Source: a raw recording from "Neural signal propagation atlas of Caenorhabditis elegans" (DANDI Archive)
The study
The authors activate single head neurons of immobilized, awake C. elegans with a cell-sized two-photon spot, usually about every 30 s, while imaging calcium across the head, to measure how activity passes between neurons and compare this with anatomical wiring. Neurons were named afterwards by NeuroPAL colour code.

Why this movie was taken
It is one excerpt of many such recordings, not chosen for what it shows. The animal is an L4 larva, wild-type background (AML462), with nuclear GCaMP6s (brighter = more calcium) and the light-activated actuator GUR-3/PRDX-2 throughout its neurons. Left: fluorescence; small spots are neuronal nuclei, much larger blobs probably not neurons. Right: dF/F against the first 7 s, orange up, blue down, saturating at ±94%, each frame averaged with the one before. The laser is aimed at OLQVL at 7.5-8.0 s (32% from left, 45% from top of each panel) and BAGL at 38.2-38.7 s (28%, 46%). A ring marks the aim from 3 s before each pulse, red during it. Frames are maximum projections of about 25 planes, 2 per second, for 59 s, so depth is lost and nuclei overlap. Motion and bleaching are uncorrected: movement gives paired orange and blue edges, and a flash only during a pulse can be laser artefact. Scale not recorded; view may be rotated or mirrored.

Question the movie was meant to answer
Does calcium change in the targeted neuron or in other neurons around each pulse, and if so where, when and in which direction?

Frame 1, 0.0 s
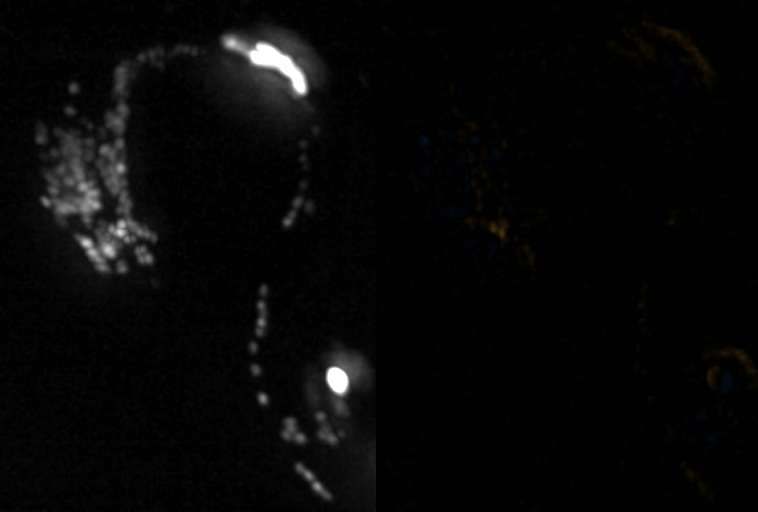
The worm's nervous system is at rest but awake, with no pulse delivered yet. GCaMP6s in each nucleus follows the neuron's calcium, so it gives a slightly delayed readout of activity in largely graded-potential cells. The crowded nuclei belong to the head ganglia. Given where the two targets lie, the group at the end away from the cord is probably the anterior ganglion, in front of the nerve ring. A string of motor neuron nuclei leaves the other end as the ventral cord, runs round the curved body and ends in small clusters, probably the tail ganglia. The two saturated masses are far larger than nuclei and are probably not neurons.

Light on GUR-3/PRDX-2 should raise calcium in OLQVL, then in BAGL. In other work, OLQ cells sense nose touch, and BAG cells sense falling oxygen and rising CO2. Partners could respond through chemical synapses, gap junctions or released neuropeptides, upward or downward.

For now, the anterior group sits only slightly above its 7 s baseline and some nuclei behind it slightly below. This could be spontaneous activity, bleaching or a small shift, since the large masses also show faint edges. Because part of that rise lies close to both targets, a later increase there must exceed this background drift.

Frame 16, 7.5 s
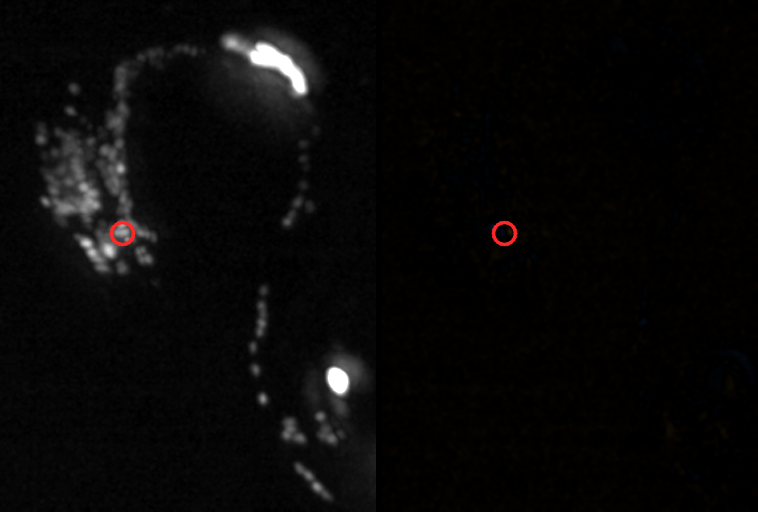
The light has just reached OLQVL, but neither it nor any other neuron shows a calcium response yet. Within the ring, dF/F stays close to baseline. That is plausible half a second or less into the pulse: GUR-3/PRDX-2 must first depolarize the cell, calcium must then enter and reach the nucleus, and GCaMP6s itself is slow. Averaging with the pre-pulse frame would also dilute an early rise. The very faint lift now spread across the field, even outside the worm, is probably stray laser light or noise rather than neural activity.

Before the pulse, most of the network was quiet at this sensitivity. The early rise in the anterior group came mainly from one nucleus at the OLQVL aim, about 40% above its later level in the first second and back down by about 2.5 s. The head moved by only a negligible fraction of a nuclear width and nearly all other nuclei stayed level, so calcium falling in that cell is at least as likely as settling movement. Slight dimming among head nuclei at 6 s did not persist. Because this nucleus wavers on its own, only a large, lasting increase at OLQVL would count as a response.

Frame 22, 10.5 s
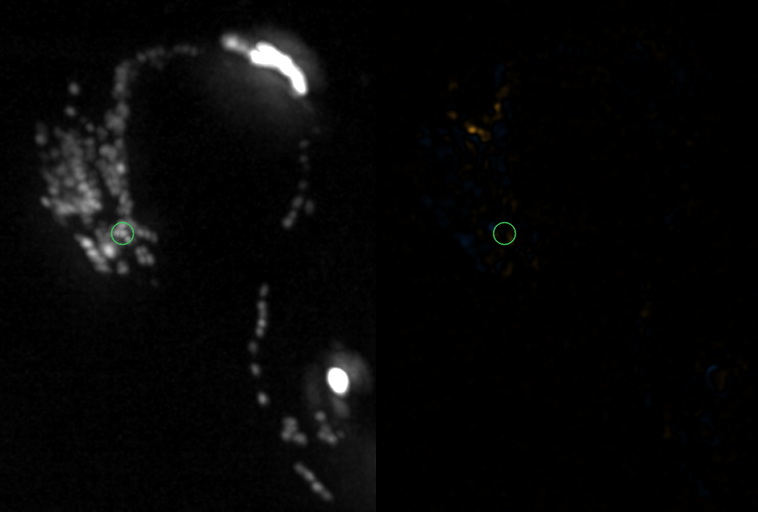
Two neighbouring neurons at the rear of the head ganglia have begun a calcium rise, about 2 s after the light on OLQVL ended. Their nuclei were almost dark before; they lift from baseline at about 9.5-10 s and strengthen in every later sweep to 10.5 s, while the head hardly moves. Steady growth confined to two compact nuclei indicates calcium entry rather than a shift. A few other patches toward the ventral cord, bright at 10.0-10.5 s beside dim ones, have not yet shown such growth and may be a small twitch. The timing allows an indirect effect of OLQVL, but one onset after one pulse cannot establish it.

OLQVL itself shows no convincing rise 2.5 s after its pulse. A faint speck inside the ring during the pulse does not grow, and what remains is a weak bright-and-dim pair. It is early to judge: in other recordings of this dataset, targeted neurons became clear anywhere from about 2 to 6 s after the light. The drive may also be too weak to see, or overlapping nuclei may hide a response. The field-wide lift disappeared within about a second of the pulse, supporting stray light.

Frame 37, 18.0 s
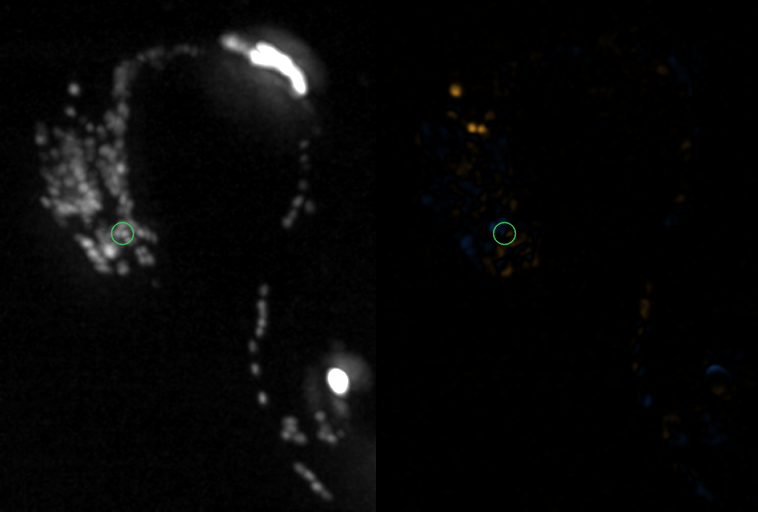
The calcium rise at the rear of the head ganglia has become large and sustained and has recruited more cells, while OLQVL remains without a clear one. The closely spaced pair climbs to several times its very dim resting level by about 13 s, stays high until about 17 s and is weaker by 18 s. A neighbour toward the ventral cord rises more weakly and has nearly faded. An isolated nucleus behind them rises later, faint at 12 s and strong by 17-18 s. These are compact, lasting signals without matching dim edges.

Staggered timing and slow decay fit graded calcium signals, slowed further by GCaMP6s. The pair could be left-right partners sharing input, but that is a guess. OLQVL may have recruited them indirectly, or they may be spontaneously active; one pulse cannot decide.

Some nuclei around the OLQVL aim stood roughly 10-20% above their pre-pulse level from about 9 to 16 s, no more than they wavered in the first seconds, and have since fallen back. In other recordings of this dataset, targeted neurons had risen far more than this by 6-8 s after the light, so a strong direct response of OLQVL is unlikely here.

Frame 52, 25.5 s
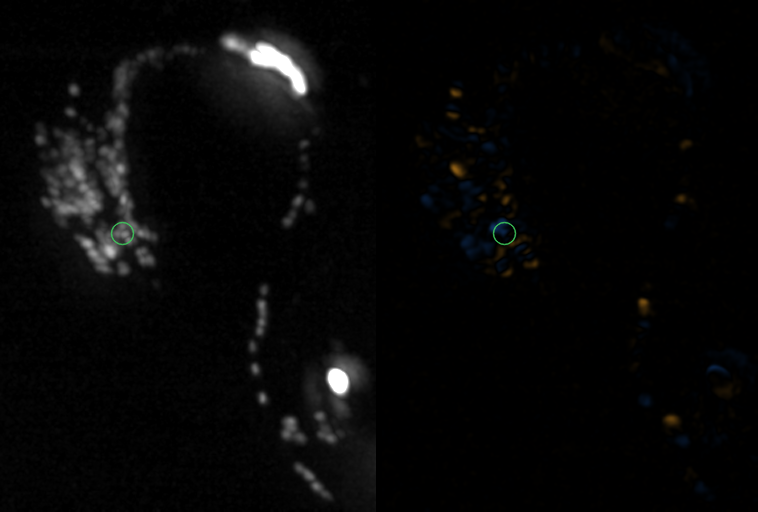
Activity is passing from one set of neurons to another rather than spreading outward from OLQVL. The rear pair loses calcium over several seconds, from still bright at 19 s to a small remnant by 25.5 s. The isolated nucleus behind it also declines, though an adjoining dim edge shows that movement now contributes. Meanwhile a nucleus midway through the head ganglia climbs from faint at 18-19 s to the strongest head signal by 25.5 s, over 50% above baseline. A second nucleus, just behind the anterior ganglion on the cord side, gains about as much over the same seconds. Such slow, compact rises suggest calcium entry. They begin or steepen about 10 s or more after the pulse, so spontaneous network activity is at least as likely as a delayed effect of OLQVL.

A nucleus in the posterior cord brightens in parallel, also by more than half, and one near the tail clusters does so weakly. They may be motor neurons joining a body-wide motor state, but that is a guess: a nearby dim patch also fits slight bending. OLQVL and several anterior neighbours dim by roughly a fifth to a third. Bleaching is too small to explain this, because the head's total fluorescence is unchanged. Calcium could be falling in these cells, or they may be slipping slightly out of focus.

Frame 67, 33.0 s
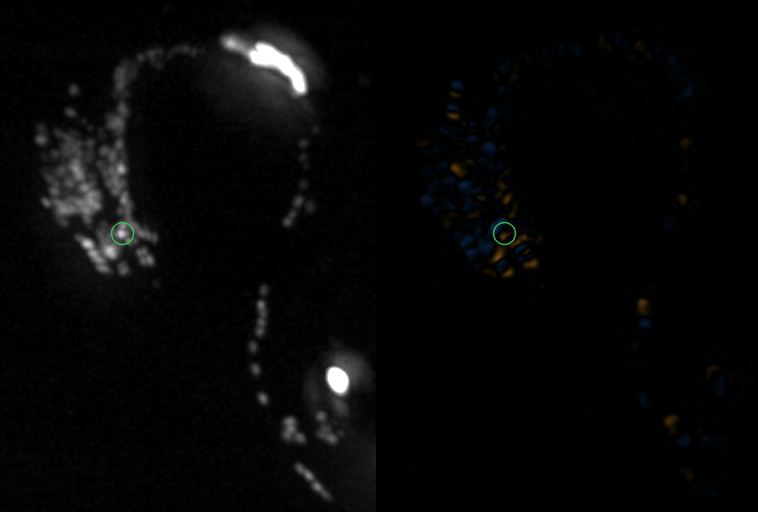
The cell at the OLQVL aim, or one overlapping it, now gains calcium while the earlier activity winds down. From about 31.5 s one nucleus inside the ring brightens, and by 33 s it stands close to twice its level a few seconds before. Its neighbours scarcely change and the anterior ganglion shifts by only a tiny fraction of a nuclear width, so calcium entry explains this better than displacement, although a focus shift confined to this cell cannot be excluded. Coming more than 23 s after its pulse, it is unlikely to be a direct response. The same nucleus was bright in the first second of the excerpt, which suggests activity that waxes and wanes on its own.

The mid-head nucleus peaks at about 28-29 s and then declines, but still holds about half its baseline above rest at 33 s. The nucleus just behind the anterior ganglion follows a similar course. The posterior cord nucleus falls only partly, and a dim patch beside it leaves some room for bending. Several head nuclei remain slightly below baseline. The head's total fluorescence has hardly fallen, so bleaching is not the reason; slight defocus or lower calcium remain possible. BAGL will therefore be stimulated against an uneven, changing baseline.

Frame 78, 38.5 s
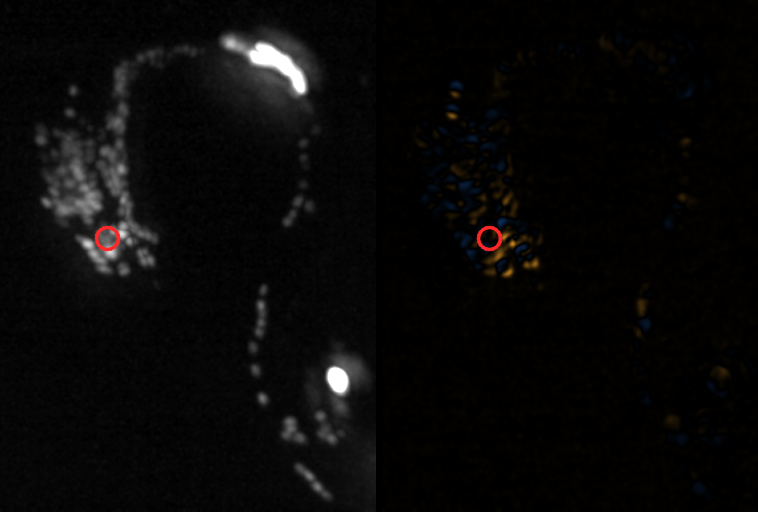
BAGL is now under the light, but neither it nor any other neuron shows a calcium response to it yet. The ring holds signal at or slightly below baseline before the pulse, and the slight brightening inside it at 38.5 s comes with the laser itself. As with OLQVL, this frame is too early to judge, since depolarization, calcium entry and GCaMP6s all take time and the averaging includes pre-pulse light. The faint lift across the field, even outside the worm, returns with the pulse, which strengthens the stray-light reading.

The network was not silent beforehand. The nucleus at the OLQVL aim, just outside the BAGL ring, keeps its raised calcium through 38 s, about twice its level before 31 s. The mid-head nucleus continues its decay and is down to about a quarter above baseline. Several anterior nuclei that had dimmed recover toward baseline. Elsewhere in the anterior ganglion, at isolated rear nuclei and in the posterior cord, bright and dim edges build up side by side as expected of slow postural drift, which is now larger at the edges of the head. Because a genuinely bright neighbour already lies beside BAGL, only growth after the pulse within its own nucleus would be convincing.

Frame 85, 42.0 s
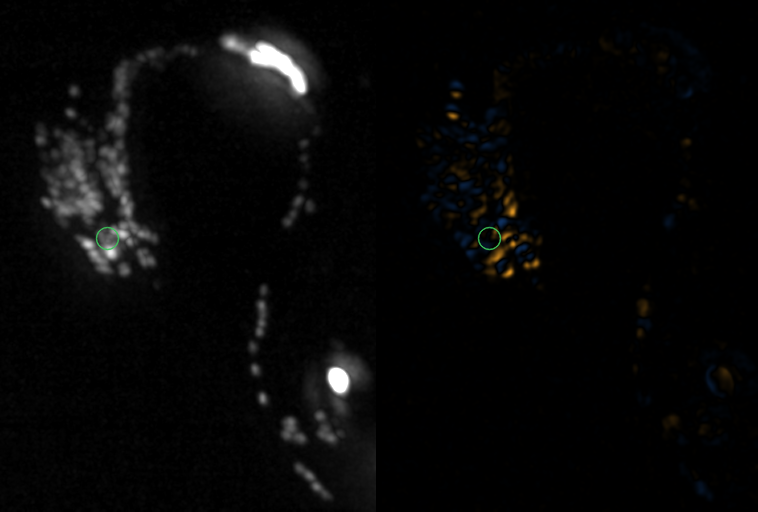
Calcium is now entering a neuron just behind the anterior ganglion, on the cord side, a little over 2 s after the BAGL pulse ended. A small, elongated group of nuclei brightens there from about 41 s, and the front one is more than half again above its resting level by 42 s. The nucleus behind it was already raised, but the front one was not, and the head drifts only slightly between these frames, so movement cannot account for the rise. It may lie in the ventral ganglion, though its identity cannot be read here. Input passed on from BAGL and spontaneous activity are both possible.

BAGL itself shows no convincing calcium rise in the nearly 4 s after its pulse. The centre of the ring stays flat, and the bright edge toward its neighbour is the nucleus at the OLQVL aim, which was active before the pulse. The wait is still short: in other recordings of this dataset, some targeted neurons became clear only 4-6 s after the light. The light may also have driven BAGL too weakly or partly missed it. The field-wide lift is gone by about 39.5 s, again as expected of stray light.

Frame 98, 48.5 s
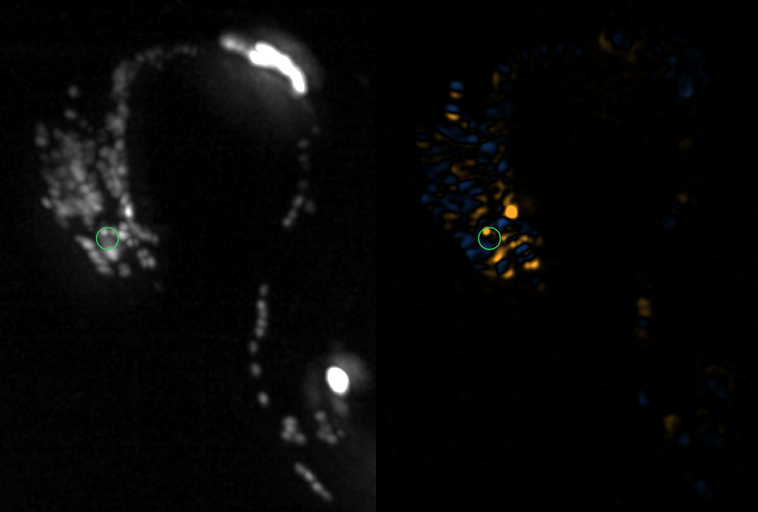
One neuron just behind the anterior ganglion, on the cord side, now carries a large, sustained calcium rise. Its nucleus strengthens through 43 s, becomes compact and saturated in dF/F by about 44 s, and stays so through 48.5 s, when it also stands out in raw fluorescence at about four times its resting level. The bright and dim edges around it change far less. Its onset a little over 2 s after the BAGL pulse could reflect input passed on from BAGL, but the earlier spontaneous-looking events make coincidence a real alternative.

A second neuron, at the rear edge of the BAGL ring, follows. Its nucleus begins to rise at about 43.5-44 s, 5 s after the pulse, has doubled by 45 s and is more than three times its starting level by 48.5 s. This may well be a direct BAGL response: in other recordings of this dataset, targeted neurons rose slowly over 5-10 s, and some sat as far from the centre of the aim. It could equally be an overlapping neighbour. The ring's centre stays flat. If the second cell is BAGL, its visible rise came after that of the first, so simple relay from BAGL to that cell is not supported by the order. The nucleus at the OLQVL aim remains raised but is starting to decline.

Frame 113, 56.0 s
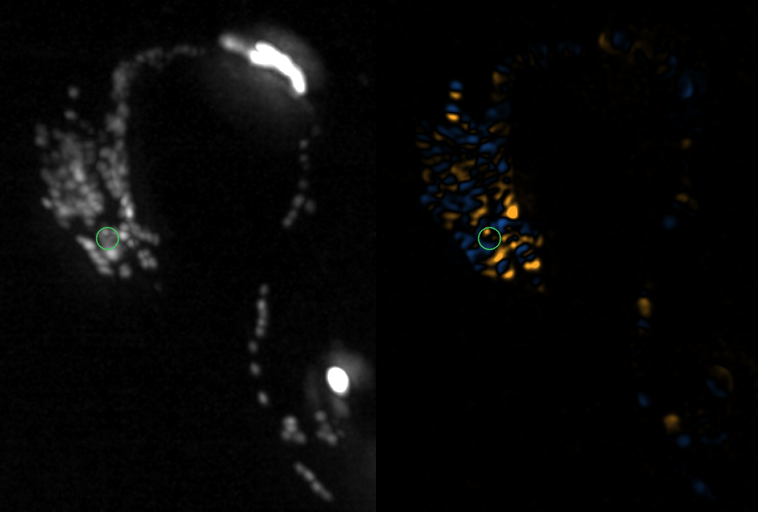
Calcium is now falling in both cells that rose after the BAGL pulse. The neuron just behind the anterior ganglion keeps a strong signal throughout, but its raw fluorescence stands out less by 56.0 s, even though dF/F, near its ceiling, barely shows the decline. It probably held a depolarized plateau for roughly 10 s and is now extruding calcium, with slow GCaMP6s and nuclear clearance stretching the decay.

The signal at the rear of the BAGL ring peaks at about 49-52 s, near three and a half times its starting level, and then falls, with over half of the increase still present at 56.0 s. Neighbouring bright and dim edges change much less, so this transient favours calcium over displacement, though it cannot show whether the nucleus is BAGL or a neighbour. The two cells rose about 3 s apart but decline over a similar period, so they may share a network input. One pulse still cannot separate that from spontaneous activity.

The mid-head nucleus that was active earlier begins to brighten again at about 55 s, and the posterior cord nucleus remains raised by about half. The paired edges elsewhere persist, consistent with a head that is settling in a shifted posture.

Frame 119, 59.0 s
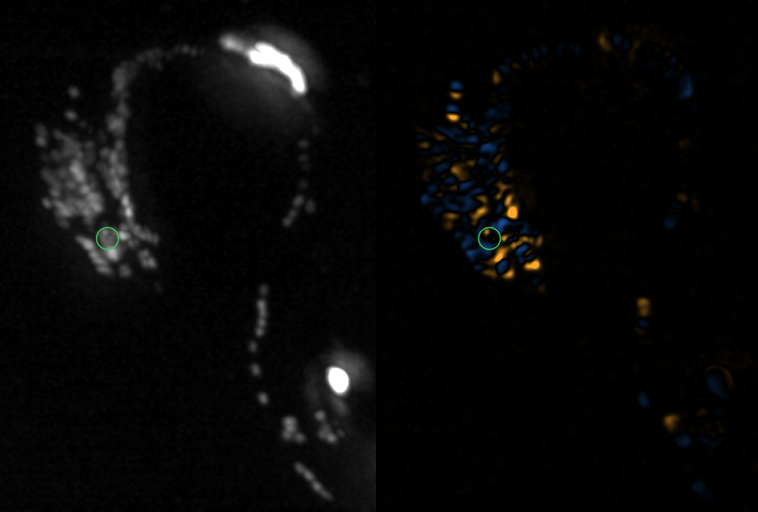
Calcium is still returning toward rest in the two late cells, while one earlier neuron becomes active again. The neuron just behind the anterior ganglion remains at nearly three times its resting fluorescence at 59.0 s, so its return to baseline is slow. The nucleus at the rear of the BAGL ring also dims but is still about twice its starting level, while the ring's centre stays flat. The mid-head nucleus that rose and fell between 18 and 40 s has been climbing again for a few seconds, to over half above baseline, and the posterior cord nucleus rises with it. Recurrence with no new pulse suggests spontaneous activity. The head is holding its shifted posture.

Over the whole excerpt, OLQVL shows no clear direct response; a nucleus at its aim gained calcium only more than 23 s later. A nucleus inside the BAGL ring rose from about 5 s after its pulse and may be BAGL, but its identity is open. Calcium also rose in other neurons, about 2 s after each pulse in the earliest, and decayed over many seconds. These could be downstream responses, but similar rises began 10 s or more after a pulse. Linking them to the targets would need repeated pulses. Bleaching is negligible, yet no dimming here is convincing inhibition, since drift and focus could produce it.

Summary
Neurons in this worm's head signal largely through graded voltage changes; calcium entry and slow nuclear GCaMP6s turn these into signals lasting seconds. Light on GUR-3/PRDX-2 should depolarize the target, which could then recruit partners through synapses, gap junctions or peptides. OLQVL, lit at 7.5-8.0 s, showed no convincing rise in the following 10 s. From about 9.5-10 s a close pair of nuclei at the rear of the head ganglia gained calcium, staying high until about 17 s, and an isolated nucleus behind them peaked near 17-18 s. A mid-head nucleus, one just behind the anterior ganglion and one in the posterior cord rose together, peaking near 26-29 s. From 31.5 s a nucleus at the OLQVL aim about doubled and stayed raised beyond the second pulse. After BAGL was lit at 38.2-38.7 s, a neuron just behind the anterior ganglion brightened from about 41 s to some four times its resting level and was still raised at 59 s. A nucleus at the rear of the BAGL ring rose from about 43.5-44 s, peaked at 49-52 s and was declining at the end. Slow head drift increasingly mixed with these signals; bleaching was negligible.

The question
Partly. OLQVL shows no clear response from 7.5 to 18 s, although targeted neurons in other recordings of this dataset rise strongly within that time; the rise at its aim at 31.5 s is too late to be direct. At BAGL the centre of the ring stays flat, but a nucleus inside the ring rises from about 5 s after the pulse. That slow course is like targeted cells elsewhere in the dataset, so it may be BAGL, or a neighbour. Calcium also rises in the rear pair about 2 s after the first pulse, and most strongly in the neuron behind the anterior ganglion a little over 2 s after the second. That neuron visibly precedes the cell in the BAGL ring. Several anterior nuclei, including the one at the OLQVL aim, dim by a fifth to a third around 18-30 s; this is not bleaching, but focus is not excluded. With one pulse per target, and rises that begin 10 s or more after stimulation, the movie cannot show causation.

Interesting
First, the two rear head nuclei rise and fall together (10-25 s). They may be left-right partners coupled by gap junctions or sharing an input. I am confident of the co-activity, not of its cause. NeuroPAL identities, then recordings in innexin mutants or after silencing one cell, would test this.

Second, the nucleus at the OLQVL aim is bright at the start, dims after the pulse and doubles from 31.5 s. It could be spontaneously active, or released from an inhibition that followed the pulse. Confidence is high that the late rise is real, low on a link to the light. Repeated OLQVL pulses, with sham pulses aimed beside the cell, would separate these.

Third, the mid-head and posterior cord nuclei rise together from about 18 to 28 s and climb again after 54 s, which might reflect a shared motor state. Confidence is low: there are only two episodes, and the cord nucleus did not fully fall between them. Longer motion-corrected recordings with a calcium-independent red marker would test it.

